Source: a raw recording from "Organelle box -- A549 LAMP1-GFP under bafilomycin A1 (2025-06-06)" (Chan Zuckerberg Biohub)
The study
Live A549 human lung adenocarcinoma cells, endogenously GFP-tagged at LAMP1 (a lysosome marker), were given bafilomycin A1 (5 or 50 nM), which blocks lysosomal acidification, or only its vehicle DMSO, and filmed on a spinning-disk confocal starting about 3 h or 20 h after treatment. Nine fields were filmed per condition.

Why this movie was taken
It is one field of the vehicle control, well 01: uninfected cells given DMSO 20 h before the first frame, with no bafilomycin. Top left: LAMP1-GFP. Top right: brightfield, one plane. Bottom left: nuclear stain (dye not named). Bottom right: merge, GFP green and nuclei magenta. There are only 4 frames, at 20, 21.65, 22.65 and 23.65 h after treatment; 0.349 µm per pixel. Cells can move, divide or detach unseen between frames. GFP is a maximum projection that may not span the cells' whole depth. Fluorescence is reduced in size and shown with gamma 0.7 and fixed contrast; the brightest parts can saturate. Bleaching, drift and focus are not corrected. Fields of one well may overlap and are not independent replicates. The field was not chosen for what it shows.

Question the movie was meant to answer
What do the LAMP1-GFP signal, the nuclei and the cells' shape look like in vehicle-treated cells, and does any of them change over the four time points?

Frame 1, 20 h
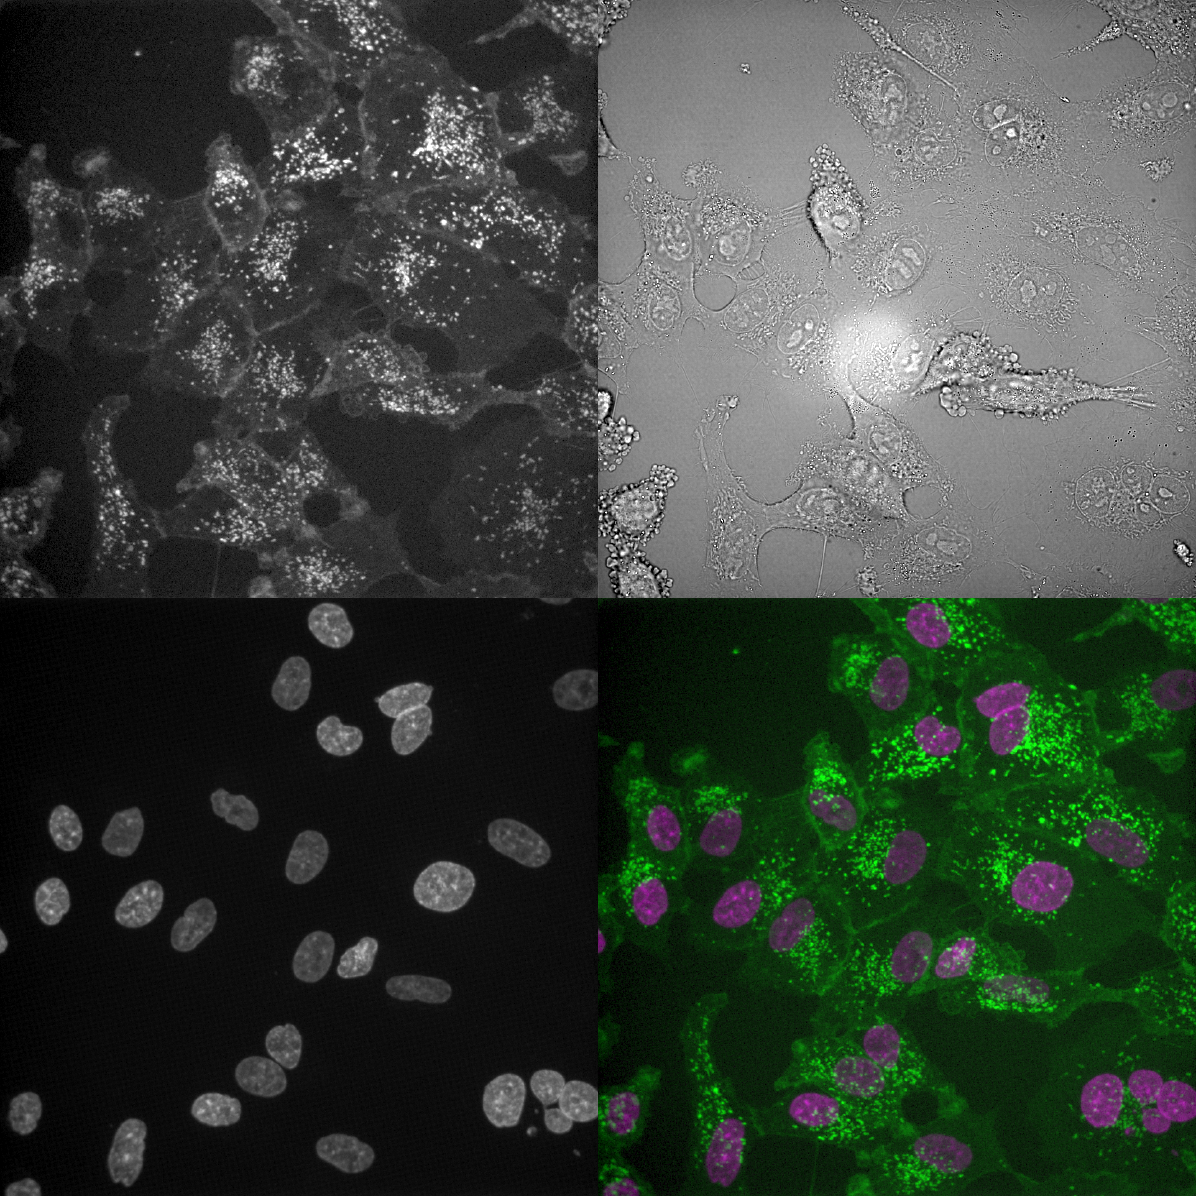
These A549 cells carry GFP on endogenous LAMP1, a heavily glycosylated protein of late endosome and lysosome membranes. Lysosomes normally receive endocytic and autophagic cargo, and V-ATPase acidifies them so their hydrolases can digest it. Bafilomycin blocks that pump. These cells received only DMSO, so they show the baseline for lysosome abundance, size and position; LAMP1-GFP marks the membrane and does not report pH.

At 20 h, most cells hold many small, separate LAMP1 puncta, often massed on one side of the nucleus with others scattered outward. In other cells, this arrangement reflects dynein and kinesin moving lysosomes along microtubules, and the cluster probably sits near the centrosome. Fainter GFP outlines cell margins, consistent with a small surface pool of LAMP1.

Most cells are flat and adherent, some with long tails or thin processes. Nuclei are mostly smooth ovals with textured chromatin and visible nucleoli, as in interphase, and I see no clear mitotic figure. The culture is not uniform: one broad cell holds several unequal nuclei and tiny DNA bodies, suggesting an earlier failed division, and a few nuclei are indented. Several narrow or contracted cells have bubbly, refractile surfaces, possibly from stress or retraction, but the nuclei visible in them are not condensed into fragments, so death cannot be concluded.

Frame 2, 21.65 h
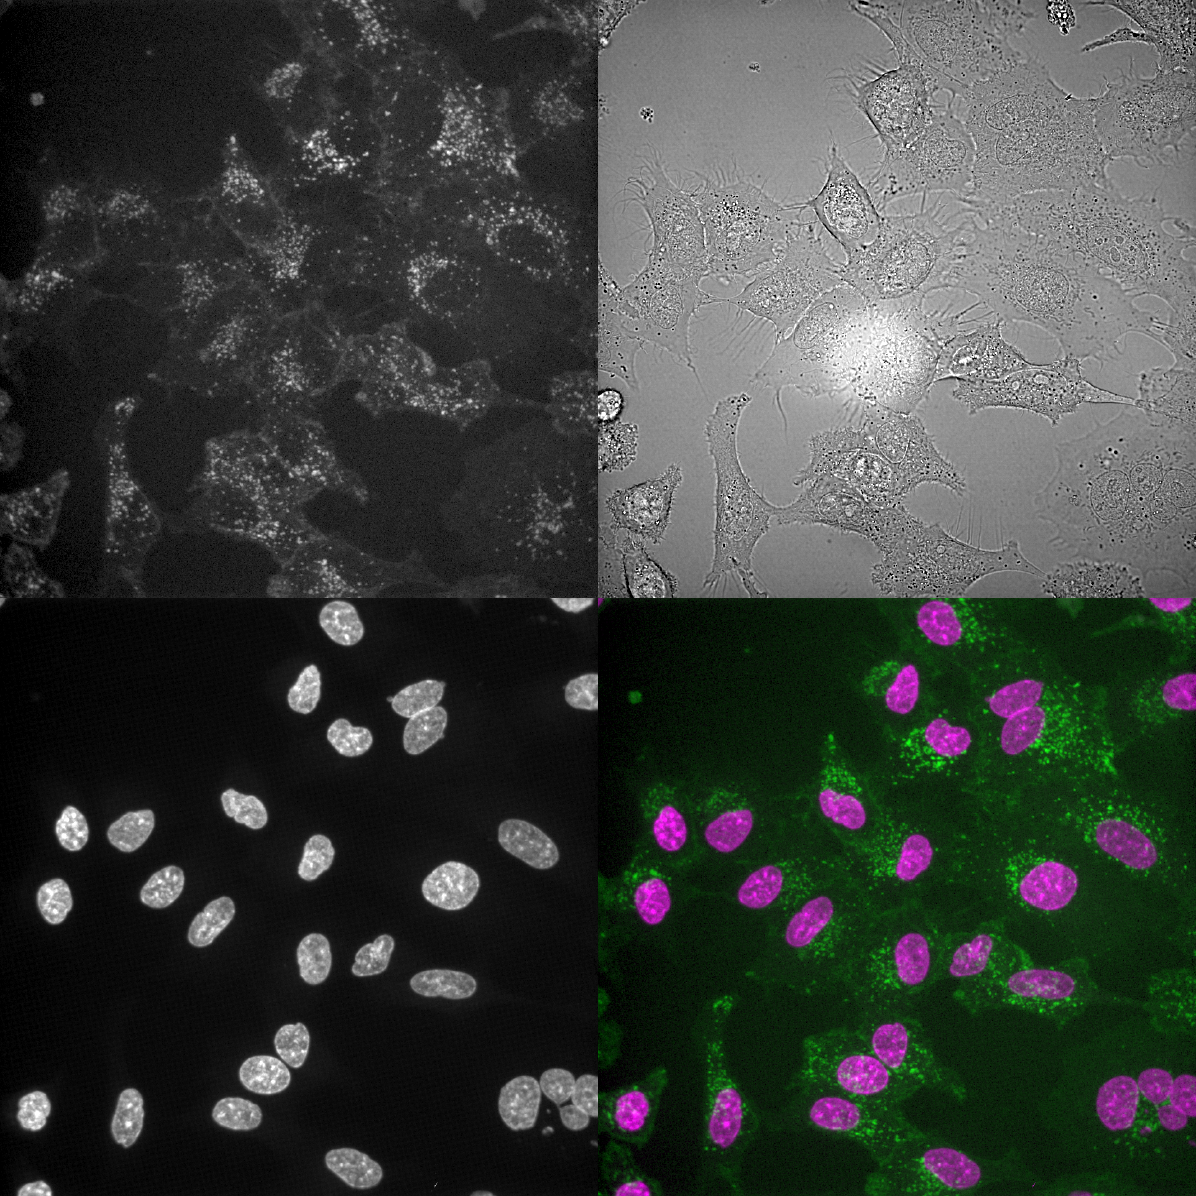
The cells stay attached through this interval, and a few pull in their margins. Most of the same nuclei can be followed, with no mitotic figure or fragmented nucleus. Near the top of the group, one cell has become narrower and its nucleus has shrunk from about 205 to 157 µm² in outline, while fine radial fibres extend from its edge. A nucleus in the centre has shrunk by about the same amount, although the typical nucleus has barely changed. Actomyosin contraction with partial loss of adhesion would probably do this, since a less spread cell flattens its nucleus less. The fibres here and on neighbours look like retraction fibres or filopodia.

The bubbly cells now look smoother and flatter. The round bleb rims that LAMP1-GFP outlined on them are also gone, so these cells have probably withdrawn their blebs and settled; the change in brightfield focus alone does not explain it. This weakens the earlier suggestion of lasting stress in them.

LAMP1 puncta remain separate and mostly beside the nucleus, so lysosome positioning is broadly kept. Their GFP is dimmer across the field, by roughly a quarter around a typical nucleus, and the surface pool fades too. Puncta in the lower, spread cells are as sharp as before, so bleaching explains this better than lost focus, though LAMP1 loss is not excluded. Nuclear stain rises about 2.4-fold with little change in nuclear size. That exceeds the doubling S phase could give, so it is probably dye still entering; Hoechst, for example, takes 100 minutes or more to saturate live cells (PMC6123973).

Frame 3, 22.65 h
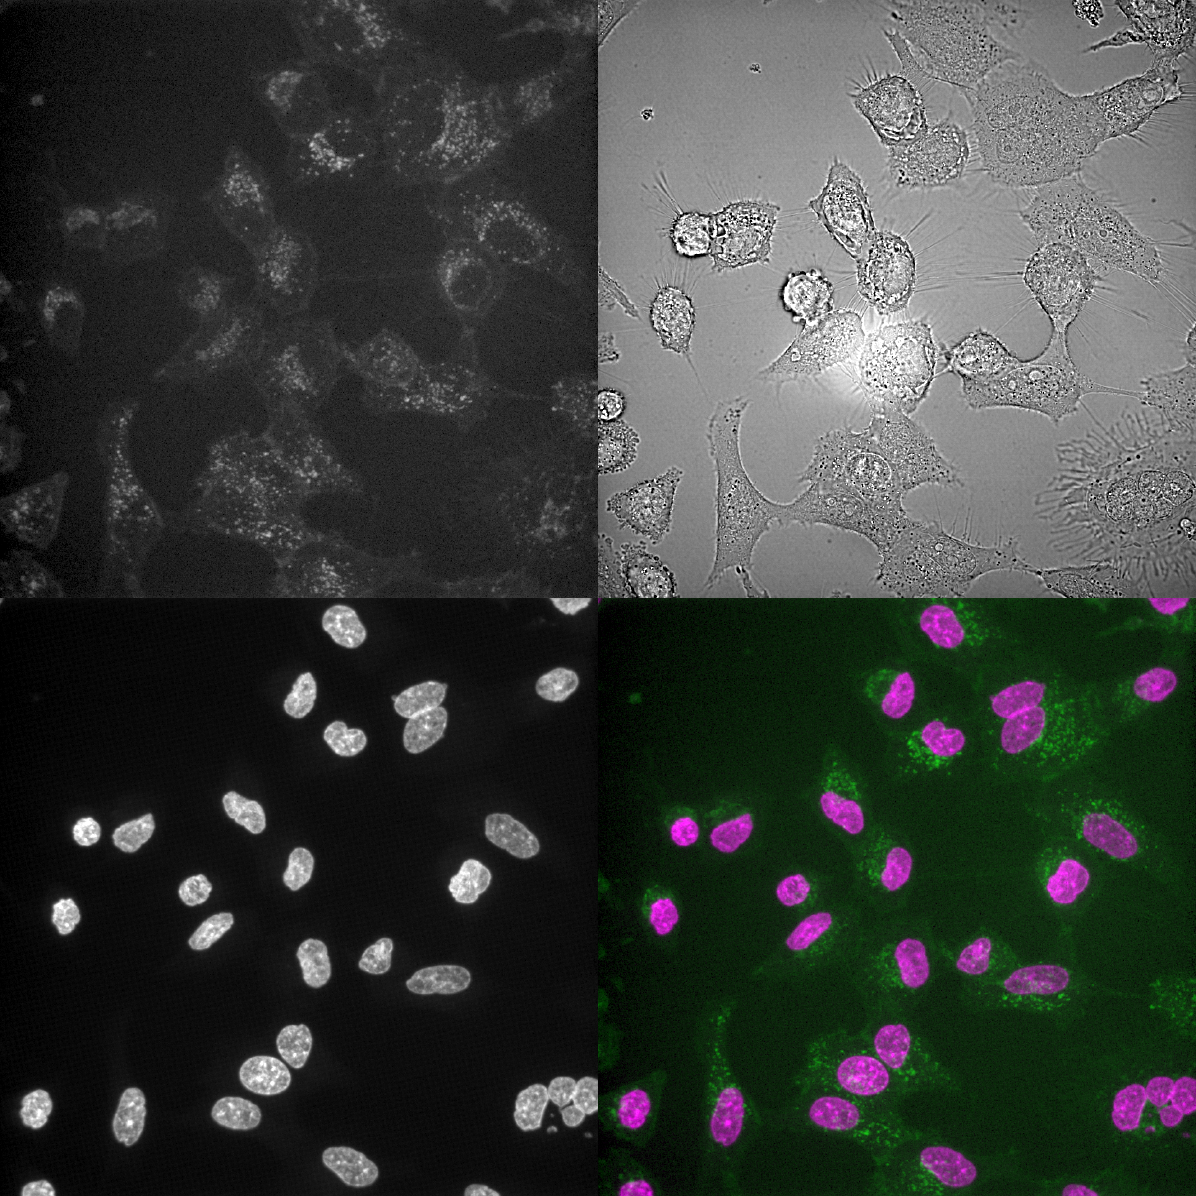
Retraction has now spread to many cells: they pull in their margins, round up and open gaps between neighbours. Cells on the left and in the centre have gone from flat to compact, and straight fibres fan out from where their edges lay. One of the first cells to become fully round already carries blebs, so membrane is pushing out where its cortex contracts or detaches. The broad multinucleated cell is also ringed by fibres, which supports the retraction-fibre reading over new filopodia. Actomyosin tension is probably outpulling adhesions; the lower cells resist and stay spread, as does the broad cell with two nuclei near the top.

Nuclei in the contracting cells become smaller, rounder or wrinkled, some losing about 40% of their outlined area in an hour, probably because less cell spreading flattens them less. In endothelial cells, rounding likewise wrinkles the lamina while nuclear volume stays constant (PMC12910434). Several shrink together with no aligned or separating chromosomes, so mitotic rounding is unlikely, and no nucleus has fragmented to show apoptosis.

Lysosomes crowd into a compact mass beside the nucleus in retracted cells, probably because the cytoplasm has shrunk around them. There the LAMP1 signal also blurs, as expected when a cell rises out of the sharp planes. In the lower, spread cells the puncta keep their sharpness and only dim, which points to bleaching over defocus. Without bafilomycin here, a shared stress such as light, dye or culture conditions is plausible; this field alone does not test it.

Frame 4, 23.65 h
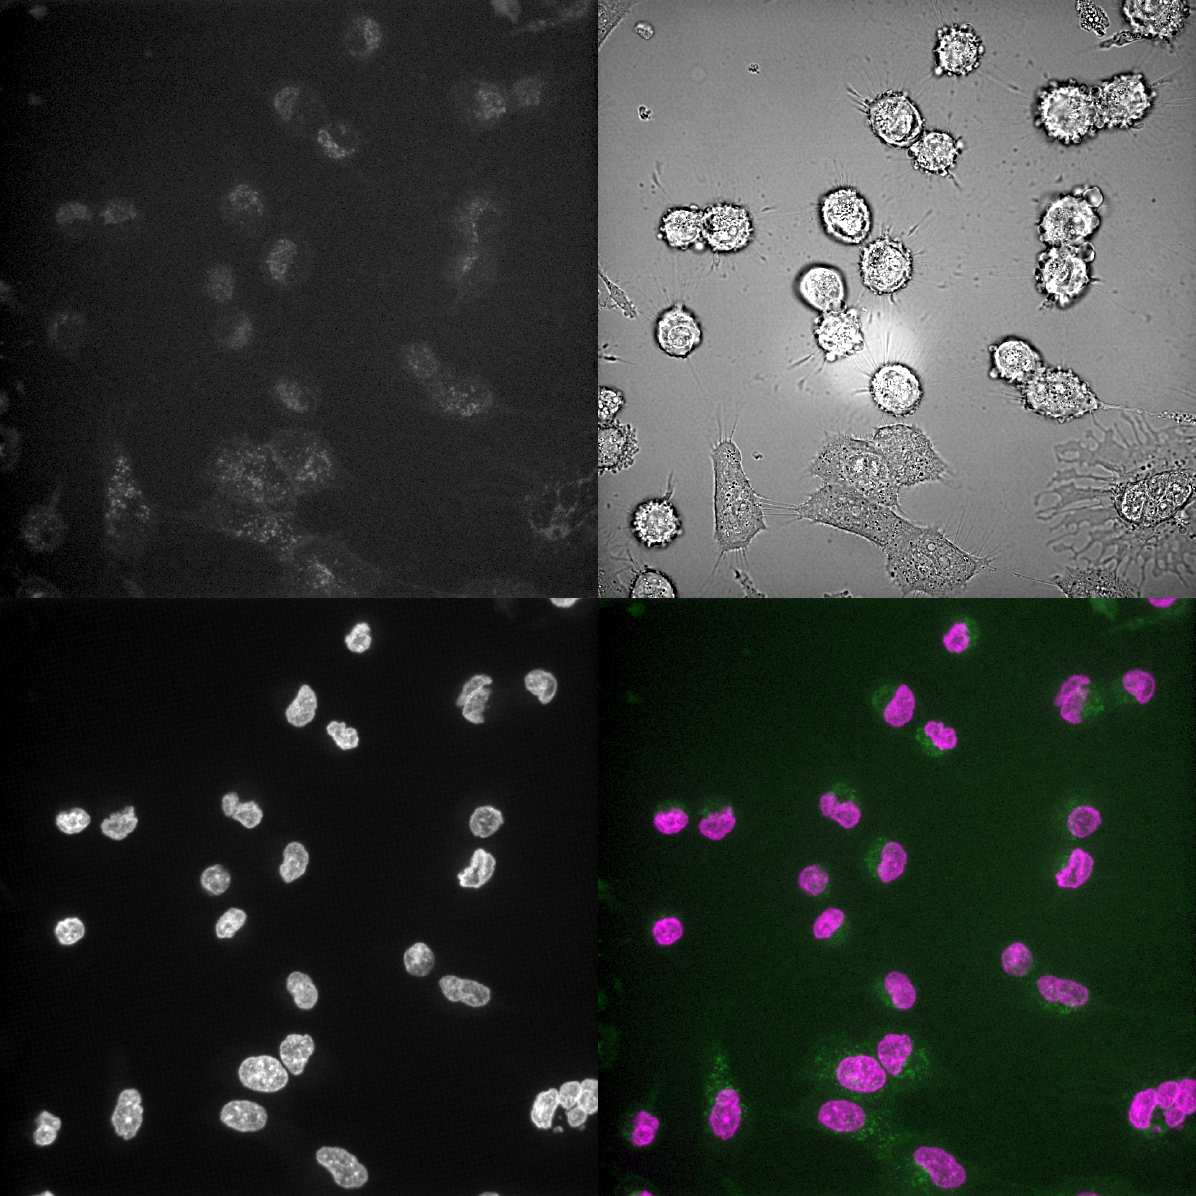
Nearly all the upper cells have now let go of their spread area: those still spread or only partly contracted an hour earlier have joined the few that were already round, making this the largest shape change of the movie. Even the broad, flat cell with two nuclei has collapsed to a ball. Retraction fibres or their remnants surround many cells, and small blebs stud most rounded surfaces, probably where contractile cortex pushes membrane outward. This widespread blebbing revives the stress reading that the 21.65 h note weakened.

Nuclei in rounded cells shrink, fold or become lobed, as expected when flattening tension is lost; the field's median outline falls from about 161 to 107 µm² in this hour. None shows mitotic chromosomes or clear apoptotic fragments, though early death remains possible. The lower group resists: those cells narrow, but their nuclei lose only about a tenth of their outline and stay mostly smooth, with scattered lysosomes. The multinucleated cell, already ringed by strands, now draws its body tight around its nuclei and leaves the strands behind.

Lysosomes in rounded cells do not spread through the cell. Most still form a cap on one side of the nucleus, so the lysosome cluster has largely survived the collapse. LAMP1-GFP also dims in the spread cells, where the puncta are still sharp, so rounding and defocus cannot explain it there; bleaching is the likelier cause, with LAMP1 loss not excluded. The later vehicle time points are therefore not a steady baseline, and nothing in this field reports the cause.

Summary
LAMP1 sits in the membranes of late endosomes and lysosomes, which receive cargo for digestion; the tag shows where these organelles are, not their pH. At 20 h most A549 cells are flat and in interphase, with many separate lysosomes massed beside the nucleus and others scattered outward. At 21.65 h a few cells pull in their margins, leaving straight fibres, while the bubbly cells lose their blebs. By 22.65 h retraction has spread through the left and centre of the group, where nuclei shrink or wrinkle and lysosomes crowd beside them. By 23.65 h nearly all the upper cells are balls, most of them blebbing, with lysosomes still capped on one side of the nucleus; a lower group narrows but stays spread. Actomyosin tension probably overcame substrate adhesion, and loss of flattening probably reshaped the nuclei. I saw no mitotic chromosomes or clearly fragmented nuclei. LAMP1-GFP dims throughout, including in spread cells with sharp puncta. The trigger is not reported here, but neighbouring fields make imaging light the leading suspect.

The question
The movie answers this partly. The 20 h frame gives the clearest vehicle picture: punctate, mostly juxtanuclear LAMP1, smooth oval nuclei and spread cells. Shape clearly changes, beginning at 21.65 h and becoming widespread at 22.65 and 23.65 h. Median nuclear outline falls from about 189 to 107 µm², mostly in the rounded cells; nuclei stay large and mostly smooth in the lower group. Nuclear stain rises about 2.4-fold by 21.65 h, probably through dye uptake. LAMP1-GFP falls at every step. Bleaching is the likeliest main cause, because puncta in spread cells dim without blurring and GFP also dims in a 3 h vehicle field that stays mostly spread; protein loss is not excluded. Three other fields of this well also show cells rounding at 22.65 to 23.65 h, to differing extents, so this field is not a lone exception. A 20 h, 50 nM bafilomycin field stays mostly spread over the same frames. The later frames are therefore a poor steady control for bafilomycin.

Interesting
1. Neighbouring cells differ in resistance: at 23.65 h the lower group remains spread while the upper cells are round. Stronger adhesion, weaker contractility or a lower light dose could explain it. In another field of this well, the strip imaged a second time by an overlapping field lost GFP faster and its cells nearly all collapsed, while most cells outside it stayed spread. That favours light dose, but it is one comparison; in other cells, light, near-UV above all, causes dose-dependent stress and persistent rounding (PMC12738901). Compare never-imaged fields and dye-free wells, vary exposure, stain paxillin and phospho-myosin, and try a ROCK inhibitor.

2. Several cells round up as touching pairs at 23.65 h, so contact between cells may outlast most substrate adhesion. Moderately sure of the contact; junctions are not labelled, and some pairs could be recent sisters. Image E-cadherin with an adhesion marker at minute intervals, and track lineage.

3. The multinucleated cell's nuclei crowd together as it retracts, leaving branched strands, and its LAMP1 signal looks net-like around dark gaps at 23.65 h. The main gaps coincide with its nuclei, so lysosomes are probably packed into the narrow cytoplasm between and around them; vacuoles are not needed to explain it. The crowding is fairly clear, the packing likely. Test with z-stacks, membrane and tubulin labels, and dextran uptake.

